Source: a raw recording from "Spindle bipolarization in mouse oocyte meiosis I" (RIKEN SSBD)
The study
The authors film live mouse oocytes, which build spindles without centrosomes, and ask which structures and proteins influence how the spindle becomes bipolar. They examine kinetochores, the kinetochore complex Ndc80 and the microtubule crosslinker Prc1.

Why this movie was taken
It is one recording of a collection that compares control oocytes with perturbed ones; the archive also holds Ndc80f/f oocytes after Prc1 RNAi. This oocyte is Ndc80f/f (floxed Ndc80) and labelled control; no deletion or RNAi is stated. Whether it received a control injection is not stated. Left: confocal fluorescence, EGFP-Map4 (microtubules, green) and H2B-mCherry (chromosomes, magenta), maximum projection of 11 planes 4 µm apart, so depth is lost. Right: transmitted light, middle plane only. 240 frames about 4.99 min apart, 0 to 1193 min; field 53 µm, 0.119 µm per pixel. The stage at the first frame is not recorded, and no treatment during filming is stated. 55 frames are missing (black). Whole-field jumps are probably re-centring. Images are smoothed, with fixed contrast and bleaching uncorrected; weak signal may be mostly background.

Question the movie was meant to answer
In a control oocyte, how do the microtubules and chromosomes change in shape, arrangement and position over time, and when?

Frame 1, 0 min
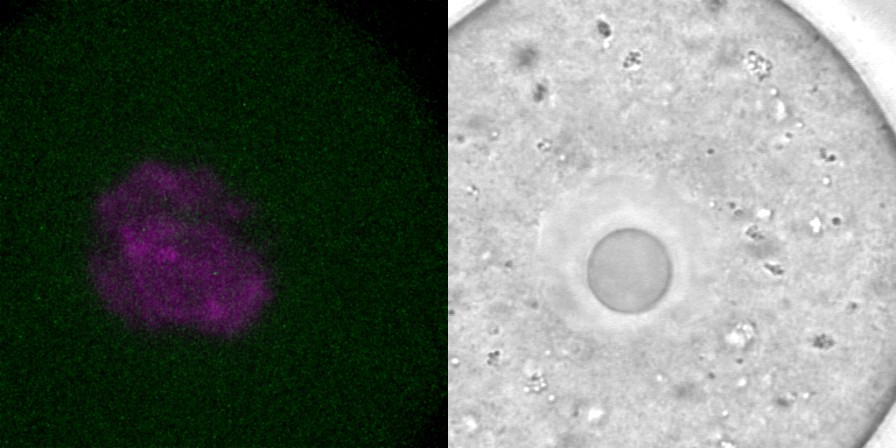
This is a fully grown mouse oocyte still in prophase of meiosis I, with its nucleus (the germinal vesicle) apparently intact. Transmitted light shows a clear, organelle-poor nucleus about 20 µm wide holding one smooth, round nucleolus about 10 µm across. H2B marks chromatin spread through that same region, with a few denser patches, so the chromosomes have not yet condensed into separate bivalents. EGFP-Map4, which binds microtubules, is only a faint haze across the cytoplasm, with no asters or spindle; a sparse microtubule network could be hidden in it.

From other work, high cAMP holds CDK1 inactive at this stage. When CDK1 activates, the nuclear envelope breaks down and the nucleolus disperses. Mouse oocytes lack centrioles, so microtubules nucleate around the chromosomes, with Ran-GTP helping, and from many acentriolar organizing centres. Motors and crosslinkers then sort this mass into two poles over hours. The study asks how kinetochores contribute: Ndc80 binds microtubule ends and, in the authors' work, is linked to Prc1, which bundles antiparallel microtubules.

This floxed but control-labelled oocyte should presumably show the normal sequence. The round nucleolus and missing spindle put the start before nuclear envelope breakdown, a baseline for timing what follows.

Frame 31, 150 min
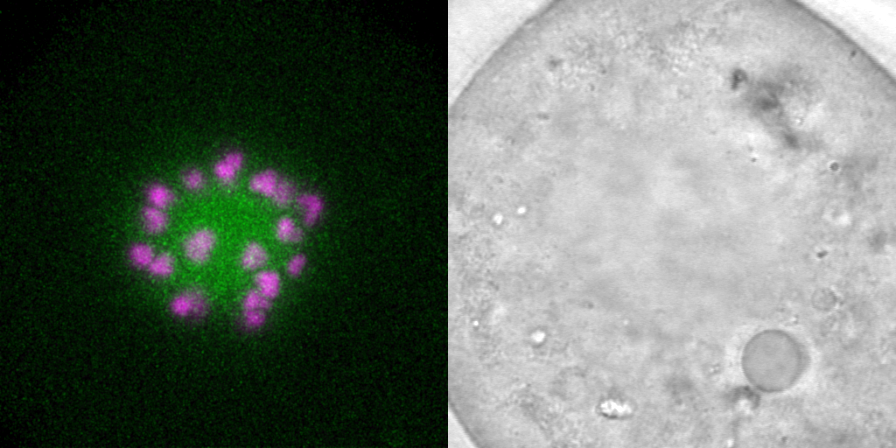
The oocyte has resumed meiosis and built a microtubule ball, with condensed bivalents over its surface but no clear poles. Microtubule assembly starts before the nucleus opens: a Map4 patch lies over one part of the nucleus by 5 min and brightens, while the border and nucleolus persist and Map4 is still slightly excluded from the nuclear region. It is probably an acentriolar organizing centre at the nuclear surface, though projection hides its depth. The exclusion is gone by 25 min, with the border faded and chromatin drawn into thick clumps, so the envelope probably broke down between 20 and 25 min. The nucleolus is no longer distinct by 35 min, and Map4 still lies to one side of the compacting chromatin, so assembly began off-centre. At 75 min the microtubules form an elongated mass with chromosomes along its edges, and by about 105 min a rounder mass surrounded by separate bivalents.

From then to 150 min this arrangement largely holds. Bivalents are probably pushed outward by growing microtubules and motors on their arms, as known in mouse oocytes. Projection cannot separate a spherical shell from a chromosome belt seen end-on, which could also hide poles. The smooth round body outside the chromosomes is probably a cytoplasmic inclusion, not the nucleolus.

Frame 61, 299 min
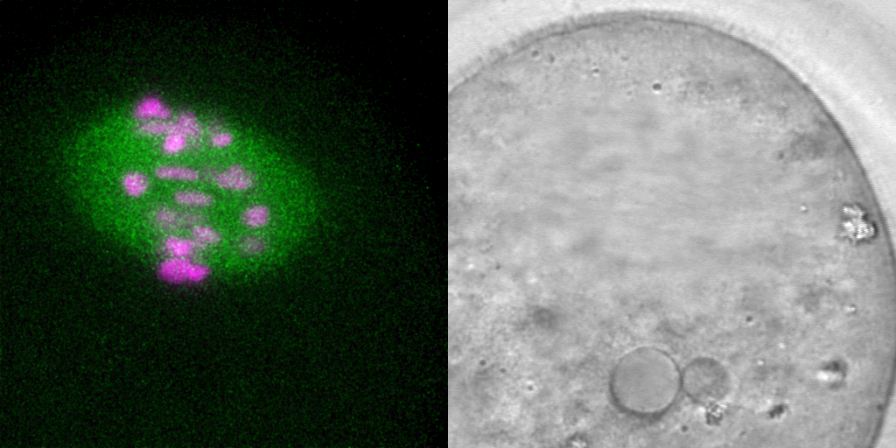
The oocyte has turned its microtubule ball into a bipolar spindle, late and fairly quickly. Through 215 min the bivalents keep their ring, about 22 µm across. By 230–235 min most form a band of similar length, with Map4-labelled microtubules on both sides and one bivalent left outside it. Elongation comes later: at 250–260 min the mass is still about as long along the band as across it, and only from about 280 min does it stretch across, from roughly 20 to 30 µm by 299 min. Its Map4 signal is slightly stronger, so it may contain more microtubules. The poles are still broad, as expected without centrosomes.

This order matches the prometaphase belt described in mouse oocytes, where chromosomes reach the future equator before KIF11 (kinesin-5) sliding elongates the spindle (PMC12457643). Crosslinkers like Prc1 probably hold the overlaps; neither is visible here. The similar ring and band sizes suggest that a belt, seen end-on, turned sideways, so bipolar sorting may have begun earlier.

Several bivalents are now stretched along the spindle axis, consistent with kinetochores being pulled toward opposite poles. Others remain off the midzone, so the chromosomes are still congressing, short of a tight metaphase plate.

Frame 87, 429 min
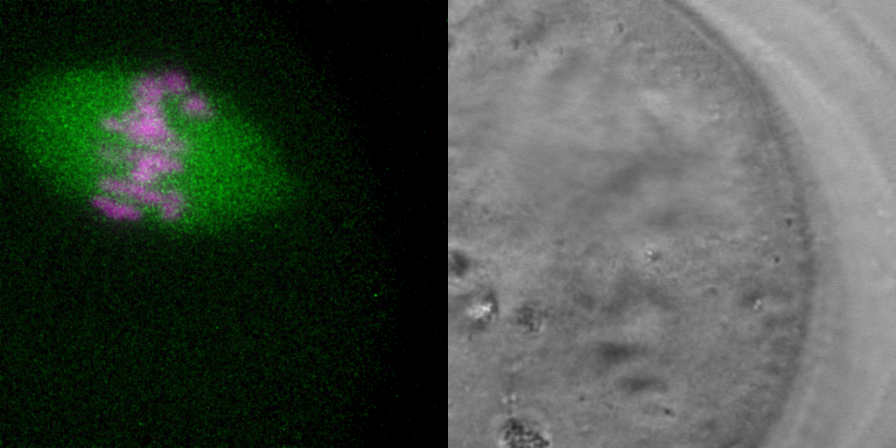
The oocyte has gathered its bivalents into a metaphase-like plate on a slightly longer, slimmer spindle. Alignment comes first and is quick: the chromosome band narrows along the spindle axis from roughly 18 µm to 13 µm by 324 min and 10–11 µm by about 340 min, as outlying bivalents move to the midzone. Many bivalents are drawn out along that axis, which suggests that kinetochores on each side are under opposing pull while chiasmata still hold the homologs together. Ndc80-dependent attachments probably carry this tension, though kinetochores are not labelled.

The spindle lengthens much more slowly than before, by only about 3 µm to roughly 34–35 µm, and its ends taper, probably as motors slide microtubules and focus the poles.

From 404 to 429 min the plate becomes slightly more ragged, with bivalents at its edges, and no homologs have separated, so anaphase has not begun. The chromosomes stay about 19–21 µm from the nearest cortex. One pole comes only slightly closer, from about 10 to 8 µm, which elongation and turning of the spindle could explain, so there is no clear migration of the whole spindle yet.

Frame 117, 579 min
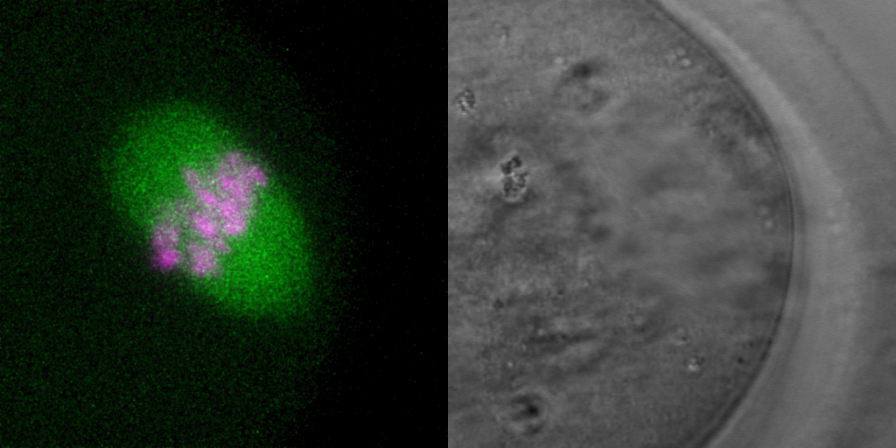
The oocyte is holding a metaphase I plate while the whole spindle moves toward the cortex. The chromosomes come from about 20 to about 15 µm of the nearest visible cortex, mostly after 475 min, and the leading pole from about 7 to about 4 µm. The spindle gets shorter rather than longer over this time (about 35 µm, then 28–31 µm from roughly 530 min), so elongation does not explain the approach and migration becomes likely. Cytoplasmic actin probably drives it, as known in mouse oocytes. The axis also turns by roughly 30°, but shifting inclusions suggest oocyte rotation contributes, and tilt could shorten the projected spindle.

Alignment is still being corrected. At 439–454 min one bivalent lies off the plate toward the cortical pole and a cluster protrudes at its edge; by 529 min most bivalents lie in parallel, stretched along the axis. The plate remains uneven at 579 min and no homologs have separated. About nine hours after probable envelope breakdown, cohesin presumably still holds them, with the anaphase-promoting complex not yet active enough to trigger anaphase.

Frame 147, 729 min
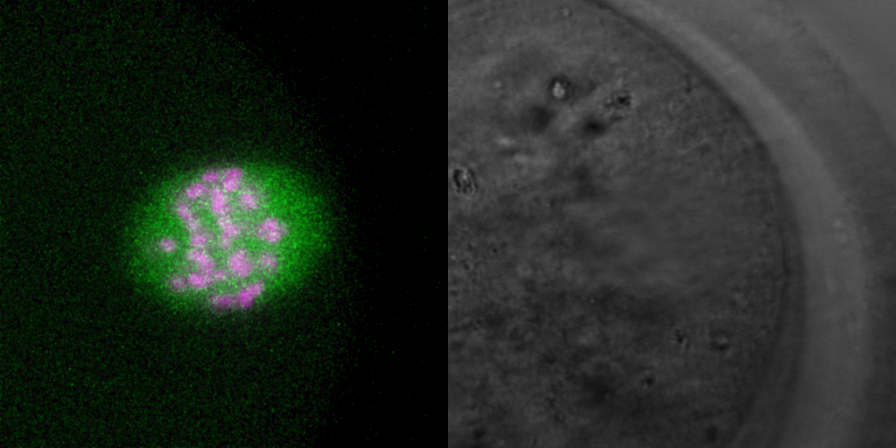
The metaphase spindle is probably tipping toward the line of sight, turning its plate more face-on rather than coming apart. Its projected length falls from about 29 µm to 23 µm by 669–689 min, then recovers only slightly to about 24 µm, while its width stays nearly constant. The bivalents spread from a band into a disc about 17 µm across, matching the earlier plate's length, with most of this change by 614 min. Inclusions also move and leave focus, so the whole oocyte may be rolling. Real spindle shortening with loss of alignment would look similar, and projection cannot exclude it.

Many bivalents now appear as separate spots, as expected when axis-stretched pairs are seen end-on. A few still lie off the main group, so full alignment cannot be judged. No homologs have split into two sets, so anaphase has not begun by 729 min. The visible axis is turning nearly perpendicular to the cortex and one end lies about 3 µm from it, with the chromosomes about 14–15 µm away, little changed, so the approach has slowed; tilt makes further migration uncertain.

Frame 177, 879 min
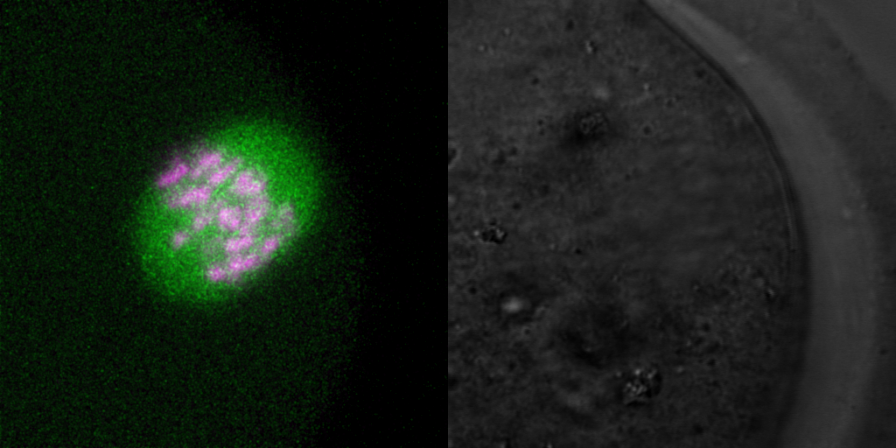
The oocyte is still in metaphase I, and its spindle has swung partly back toward the image plane, showing its plate more from the side. Projected spindle length rises from about 23–24 to 27 µm by 809 min, while the chromosomes narrow along the axis from about 14 to 12 µm, making a broad band about 17 µm long. From 804 min many bivalents lie parallel, drawn out along the axis, which suggests that opposing kinetochore pull persisted. This favours tilt over real collapse, but the spindle does not regain its earlier 34–35 µm, so some real shortening is possible. The later fall to about 25 µm may be renewed tilt.

The spindle axis also turns roughly 30°, with moving inclusions again suggesting oocyte rolling. The leading pole draws back to about 4–5 µm from the cortex at 774–809 min and returns to about 2–3 µm by 854 min, with no net approach, so migration has largely stalled.

A small chromatin body repeatedly sits off the plate toward the inner pole; it may be a misaligned bivalent or one end of a stretched one. No homologs have separated about 14 hours after probable envelope breakdown, later than the roughly 7–9.5 hours reported for anaphase and polar-body extrusion in other cultured mouse oocytes (PMC6168559, PMC2082075). Persistent checkpoint signalling or imaging stress could explain the delay; neither is measured.

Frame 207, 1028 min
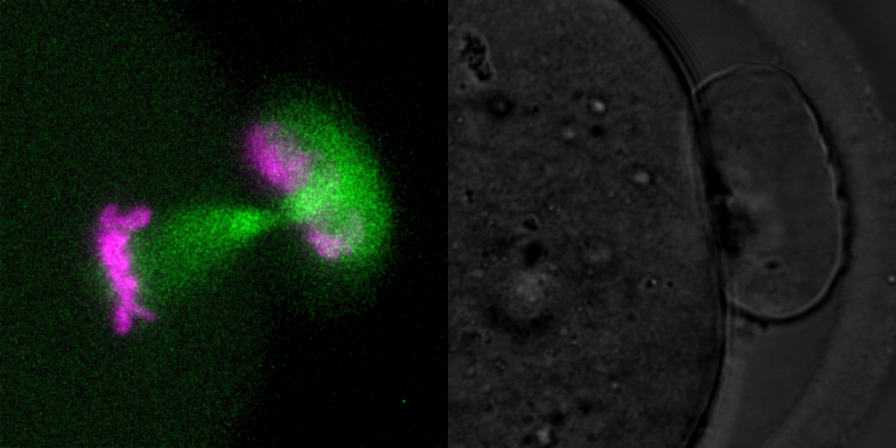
The oocyte has completed homolog segregation and is pinching off its first polar body. At 909 min the bivalents still form one compact group; at 919 min about 40 small bodies replace the roughly 20 bivalents, so homologs are probably already parting, and by 924 min two chromosome sets lie about 16 µm apart, with no laggards between them at 929 min. Anaphase therefore began at about 909–919 min, roughly 15 hours after probable envelope breakdown: late, but not a permanent arrest. The sets overlap in projection at 919 min yet are well apart five minutes later, so the spindle probably swung into the image plane as it lengthened. The anaphase-promoting complex presumably freed separase to cut arm cohesin.

The cortex begins to bulge at 919 min and the barrel of microtubules between the sets reaches into the bulge by 924 min. In other mouse oocytes CDK1 loss triggers actin that pushes the anaphase spindle into the cortex (PMC6168559). By 938 min a furrow, probably driven by an actomyosin ring, has pinched the midzone into two cones, and by 948–953 min the sets are about 31 µm apart. Map4 dips at the neck, where Prc1-rich antiparallel overlaps usually form.

By 1028 min a thin microtubule bridge remains, so final abscission is unproven. The egg's anaphase microtubules are fading, but Map4 is rising over its compact chromosome plate, the likely start of a new array. Polar-body chromatin has moved back toward the neck in at least two clumps among strong Map4 signal.

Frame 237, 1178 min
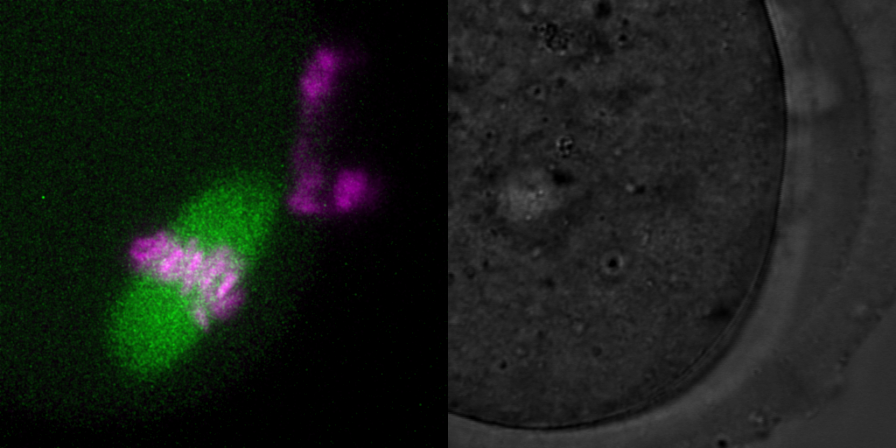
The oocyte has gone straight into meiosis II and now holds a bipolar spindle with a metaphase plate. No nucleus re-forms, consistent with CDK1 rising again. From 1033 min a new Map4-rich mass grows on the chromosome row itself while the old midzone cone still reaches the neck; the cone shrinks to a faint remnant by 1053 min, when separate bodies lie in a mass already about 26 µm long. It lengthens along that row, roughly at right angles to the anaphase axis, to about 30 µm by 1063 min. At 1078 min chromosomes are scattered toward both ends; by 1103 min most form a band. The last visible outlier, near one pole at 1128 min, has joined the plate by 1153 min. Assembly and alignment thus take about 75–125 min, against several hours in meiosis I. Chromosomes drawn out along the axis suggest that sister kinetochores are bioriented, with centromeric cohesin holding sisters together. The oocyte will probably arrest here through Emi2.

The polar body degenerates. To 1128 min it is a thin crescent, about 34 by 10 µm, full of strong Map4 around strung-out chromatin. By 1143 min it has swollen into a rounded body about 22 by 17 µm with even, weaker Map4, so its microtubule array has come apart. Map4 fades further and is gone by 1173 min, while H2B remains. Osmotic swelling followed by membrane rupture is the likeliest cause; the body also leaves transmitted-light focus from 1153 min, so movement may contribute to the fading.

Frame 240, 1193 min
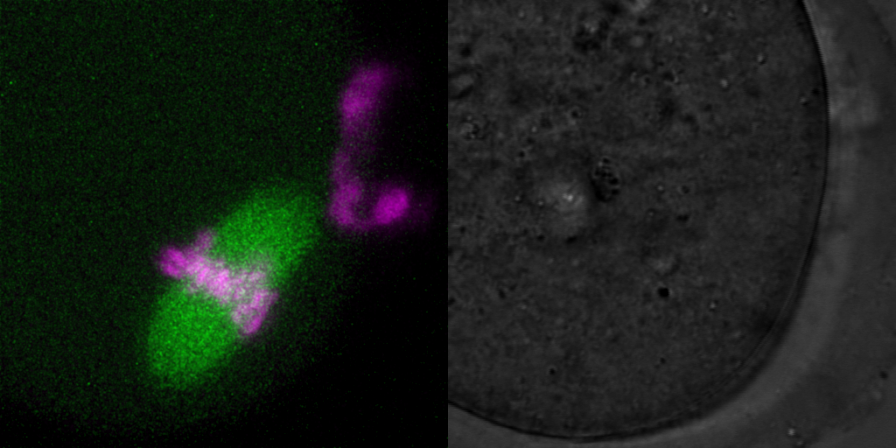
The egg holds its metaphase II state: over these last 15 minutes the spindle stays bipolar and about 29 µm long, its plate stays near 15 µm, and no chromatid sets have separated. The shared displacement of spindle, cortex and polar-body chromatin reflects whole-oocyte movement. Chromosomes still protrude slightly from the plate, first toward one pole and then also toward the other, which could be small kinetochore-driven adjustments or rolling. This fits a CDK1-high metaphase II arrest maintained by Emi2, but 15 minutes of stability cannot establish arrest.

The spindle axis lies roughly parallel to the nearest cortex, the usual mouse metaphase II arrangement, although projection leaves its true depth and distance uncertain.

The polar-body H2B persists as diffuse, strung-out chromatin without detectable Map4. Coming after the body swelled and its Map4 spread evenly and faded, this fits a ruptured, degenerating polar body whose soluble contents have leaked while chromatin stays behind; membrane integrity was not measured.

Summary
A mouse oocyte without centrioles builds its spindle around its chromosomes, and probably motors and crosslinkers then sort the microtubules into two poles. This oocyte began in prophase, with a nucleus and nucleolus and no visible spindle. A Map4 patch appeared over the nucleus by 5 min, before the envelope probably broke down at 20–25 min. By about 105 min Map4-labelled microtubules formed a ball ringed by separate bivalents. The bivalents formed a belt by 230–235 min, and the spindle lengthened across it from about 280 to 299 min. They gathered into an uneven plate by about 340 min, on a spindle about 34–35 µm long. The spindle then approached the cortex, mostly at 475–570 min, probably moved by actin. Its apparent shortening from about 530 min was probably largely tilt, because a partial side view returned by 809 min, though some real shortening is possible. Homologs began to separate at about 909–919 min, and the oocyte pinched off a polar body. Without re-forming a nucleus, the egg assembled a second, elongated spindle by about 1063 min. That spindle held a plate until 1193 min, consistent with metaphase II arrest, though too briefly to prove it. The polar body swelled by 1143 min and had lost its Map4 by 1173 min.

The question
The movie answers this partly. The order is clear: nucleus (0 min), microtubule ball with peripheral bivalents (105–215 min), chromosome belt (230–235 min), elongated bipolar spindle (299 min), plate (340 min), segregation (909–924 min), polar-body neck (938–1048 min) and second spindle (1063–1193 min). The spindle also moved toward the cortex before anaphase. The onset of bipolarity is less certain: a belt became visible between 215 and 235 min, but projection could hide earlier poles. Tilt and missing frames limit lengths and exact times. Kinetochores, Ndc80 and Prc1 are not labelled, and one oocyte cannot show what is typical, so the movie describes a sequence without testing its mechanism.

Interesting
1. Anaphase came about 15 h after probable envelope breakdown and 9–10 h after plate formation, against roughly 7–9.5 h from breakdown in other mouse oocytes (PMC6168559, PMC2082075). Some chromatin seemed to remain off the plate. Persistent checkpoint signalling is possible, as is imaging stress. The delay is fairly certain, its cause is not. Mad2 imaging, an Mps1 inhibitor and unimaged siblings would separate these.

2. The second spindle became bipolar and mostly aligned within about 75–125 min, against several hours in meiosis I. Its Map4 grew on the chromosome row, at right angles to the anaphase axis, while the old midzone cone shrank. Nucleation at already clustered chromosomes is therefore a likely reason, though reused tubulin or inherited microtubules could help. I am confident of the difference, not the reason. Depolymerising microtubules briefly after anaphase, then washing out the drug, would test inheritance.

3. The polar body kept strong Map4 until 1128 min, then swelled to a rounded body with even, fading Map4 and was left as strung-out chromatin. The sequence is clear; rupture of its membrane is the likely cause but was not measured. Deeper stacks and a membrane-integrity dye would help.

